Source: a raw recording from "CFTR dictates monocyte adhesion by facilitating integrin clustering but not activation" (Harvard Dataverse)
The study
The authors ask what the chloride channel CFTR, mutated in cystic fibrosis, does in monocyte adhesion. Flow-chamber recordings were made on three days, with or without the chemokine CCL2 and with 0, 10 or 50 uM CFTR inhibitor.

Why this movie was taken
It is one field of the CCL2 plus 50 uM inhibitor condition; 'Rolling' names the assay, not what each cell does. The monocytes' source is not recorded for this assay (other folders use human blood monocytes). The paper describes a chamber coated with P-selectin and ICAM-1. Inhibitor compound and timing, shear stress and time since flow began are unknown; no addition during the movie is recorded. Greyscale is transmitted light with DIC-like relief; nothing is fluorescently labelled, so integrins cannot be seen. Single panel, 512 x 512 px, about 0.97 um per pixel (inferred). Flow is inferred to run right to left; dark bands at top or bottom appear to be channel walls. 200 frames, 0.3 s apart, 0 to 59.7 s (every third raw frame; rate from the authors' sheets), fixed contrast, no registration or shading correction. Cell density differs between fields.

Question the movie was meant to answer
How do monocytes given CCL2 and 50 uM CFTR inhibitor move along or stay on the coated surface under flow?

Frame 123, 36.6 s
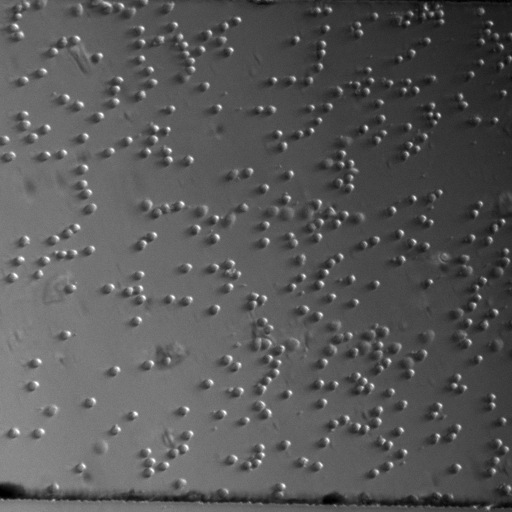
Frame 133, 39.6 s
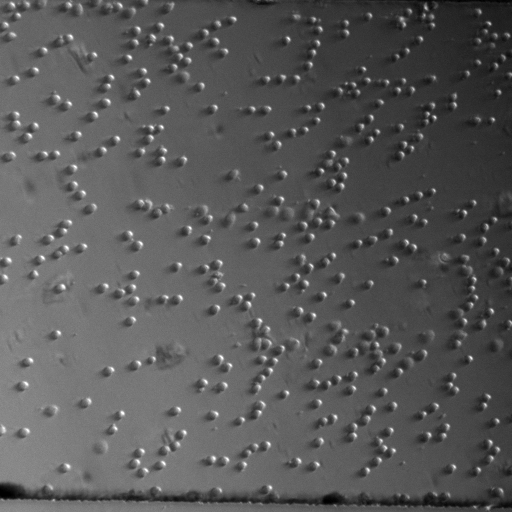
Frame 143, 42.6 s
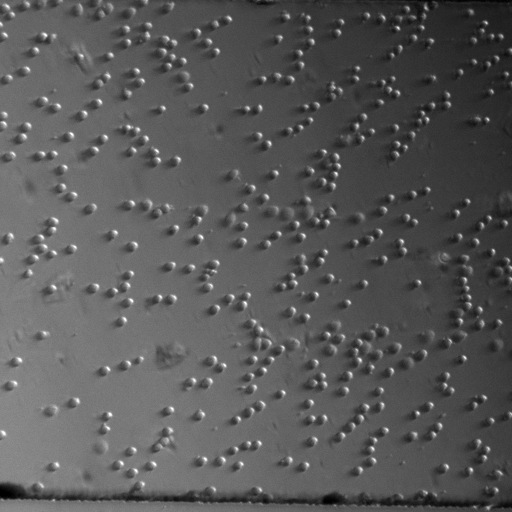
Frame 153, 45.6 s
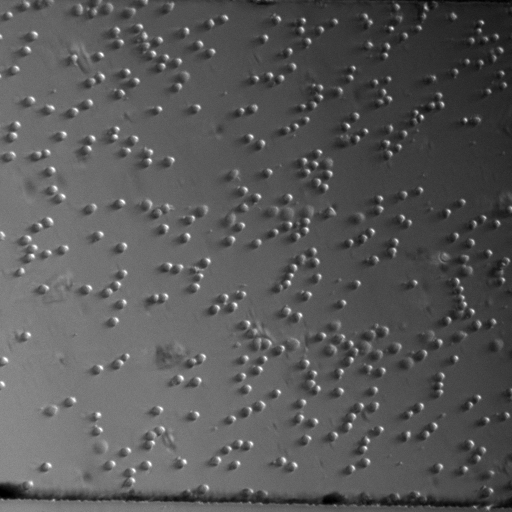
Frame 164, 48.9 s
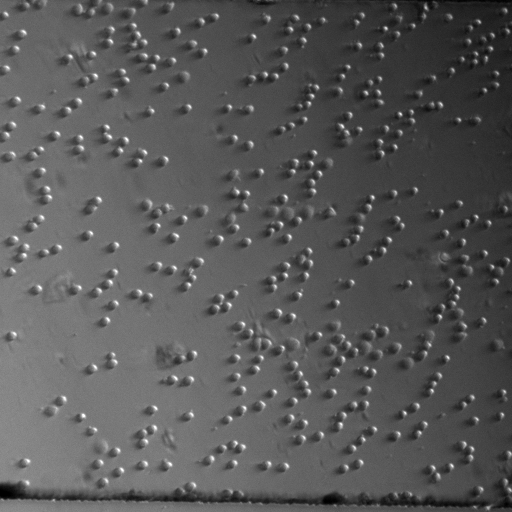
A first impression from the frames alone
One monocyte appears to hop along a series of fixed cells, then vanishes at the last one. The roller lost beside the arrest-like cell at 53.1-53.4 s can be followed back with fair confidence. At 33.9 s a compact cell lies against a fixed soft-edged cell. By 35.7 s it is about 40 µm farther on and nearly stalled at the fixed cluster. Between 37.5 and 39.6 s it crosses that cluster, gaining another roughly 40 µm. It creeps at about 3 µm/s across open coating, reaches the arrest-like cell by about 47 s, slows over it and is gone by 53.4 s. The notes report these as separate events. If this is one cell, a single monocyte repeated the cycle of stall and hop at successive fixed cells, with normal rolling in the last gap, and only the last encounter ended in loss. That would favour contact over a weakly adhesive cell as the cause of the hops. A cell lifted onto another probably has fewer P-selectin bonds and stands higher in the flow.

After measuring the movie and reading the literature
Rolling monocytes hop when pressed against stuck cells
In one recording a rolling monocyte hopped past stuck cells and was then swept away, and 15 of 127 other rollers that met a stuck cell hopped while against its upstream side, far more often per second than on open surface, but the featured cell also hopped once with nothing touching it and the pattern is not firmly repeated elsewhere.

First, what failed. The link between contact and loss could not be measured, because many apparent losses are detection merges. Raw-rate tracking is impossible with every third frame. The contact effect repeats in one of five other movies, on five events, four after an image check.

A monocyte rolling on P-selectin is held by a few short-lived bonds. The first reader proposed that one such cell hopped along stuck cells and was then lost, driven by contact rather than weak adhesion.

The identity claim holds. The roller passes a compact fixed cell at 31.5-32.1 s, crosses a soft-edged one at 33.9-34.8 s, stalls, jumps onto a small fixed cluster at 37.5-37.8 s, jumps past it at 39.0-39.3 s and creeps on at about 3 um/s. It vanishes beside the arrest-like cell at 53.1-53.4 s. Frame 116 shows it faintly on both sides of the fixed cell. Motion within an exposure or frame blending in the stored movie may cause that double image and the streak in frame 157; neither creates the positions before and after. One detail is wrong: at 46.5-47.1 s it jumped about 15 px over open coating.

The contact claim was tested on all rollers. Within 4-14 px upstream of a fixed cell there were 17 hops in 708 cell-seconds, 24 per 1000, against 3.4 for shifted maps; farther upstream and just downstream are at null level. Without the focal cell, 127 cells gave 15 hops in 701 s at contact and 2 in 1805 s on open coating. Fifteen of the 17 pass an image check, but two reversed pseudo-hops pass too, so a few are probably false. Sampling every 0.3 s could swap labels in clusters; isolated fixed cells give the same rate (10 in 376 s). Most hops occur elsewhere: 50 of 86 near other rollers, so crowding in general may contribute.

In four movies without CCL2 the contact-to-open ratio is 1.1-2.1, unresolved, with poorer tracking. No other cell in this movie made two upstream-contact hops, so the focal cell is atypical and weak adhesion probably contributes. Lifting, bond number and height are untested.

Tether-rupture jumps are known (PMC4928115), and stuck cells are known to alter local shear and drag (PMC3281875). What remains new is the upstream-face excess, in one movie. The source paper could not be opened; its record is silent. Best reading: obstacle mechanics acting on a loosely held cell, a caution for velocity analysis in crowded fields, with nothing established about CFTR.

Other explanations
1. A weakly adhesive cell that would hop anywhere. For: open hop at 46.5-47.1 s, several hops where other cells show at most one, final loss. Against: the population effect persists without it. As contributor about 65%; as sole cause about 15%.
2. Different cells swapped at each step. For: 0.3-s sampling, dense field. Against: double image in f116, one cell in the gap, no competing arrival. About 5%.
3. Tracking artefact. It explains many counted losses and perhaps 2-4 contact hops. Against as the whole effect: 15 of 17 pass the image check, isolated fixed cells give the same rate. About 7%.
4. Spontaneous tether rupture unrelated to contact. It fits open hops, including this cell's, not the upstream-contact excess. About 10% for the series.
5. Poorly coated strip under the fixed cells. Against: same-lane 24-40 px upstream 6.3 and just downstream 2.0, at null level. About 7%.
6. General crowding: hops are also raised near other rollers (6.8 vs 1.6 per 1000 cell-s), and contact with rollers was not excluded at fixed cells. As a contributor about 40%.
7. CCL2 or CFTR inhibition. Not testable: one day, no CCL2-only movie, unmatched density.

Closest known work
Nearest, PMC4928115 (opened): neutrophils rolling on P-selectin jump forward when a tether breaks, and several breaks in about 0.5 s gave a very large jump. Same: sudden forward jumps of selectin rollers. Differs: no stuck cell involved; neutrophils. Left as new: the concentration of hops on the upstream face of stuck cells, counted in one movie.
PMC3281875 (opened): shear above an adherent cell is over 2-fold the upstream wall shear, while drag on a cell beginning to interact with it falls. It could fit stall then hop; no rollers hopping over.
PMC13685610 (opened): same group, no hops in the passages read.
PMC8230032: abstract only, not opened. Multi-particle rolling models are recalled, not found.

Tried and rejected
First crops and kymograph used the wrong rows, redone. Automatic loss rates rejected after viewing; the background-return filter is still imperfect. Focal positions before f107 have low template scores; origin before 31.5 s not established. Earlier wording that most rolling failures are at stuck cells was dropped: only 24 of 86 hops are near fixed cells. A CCL2 or inhibitor effect is not claimed.

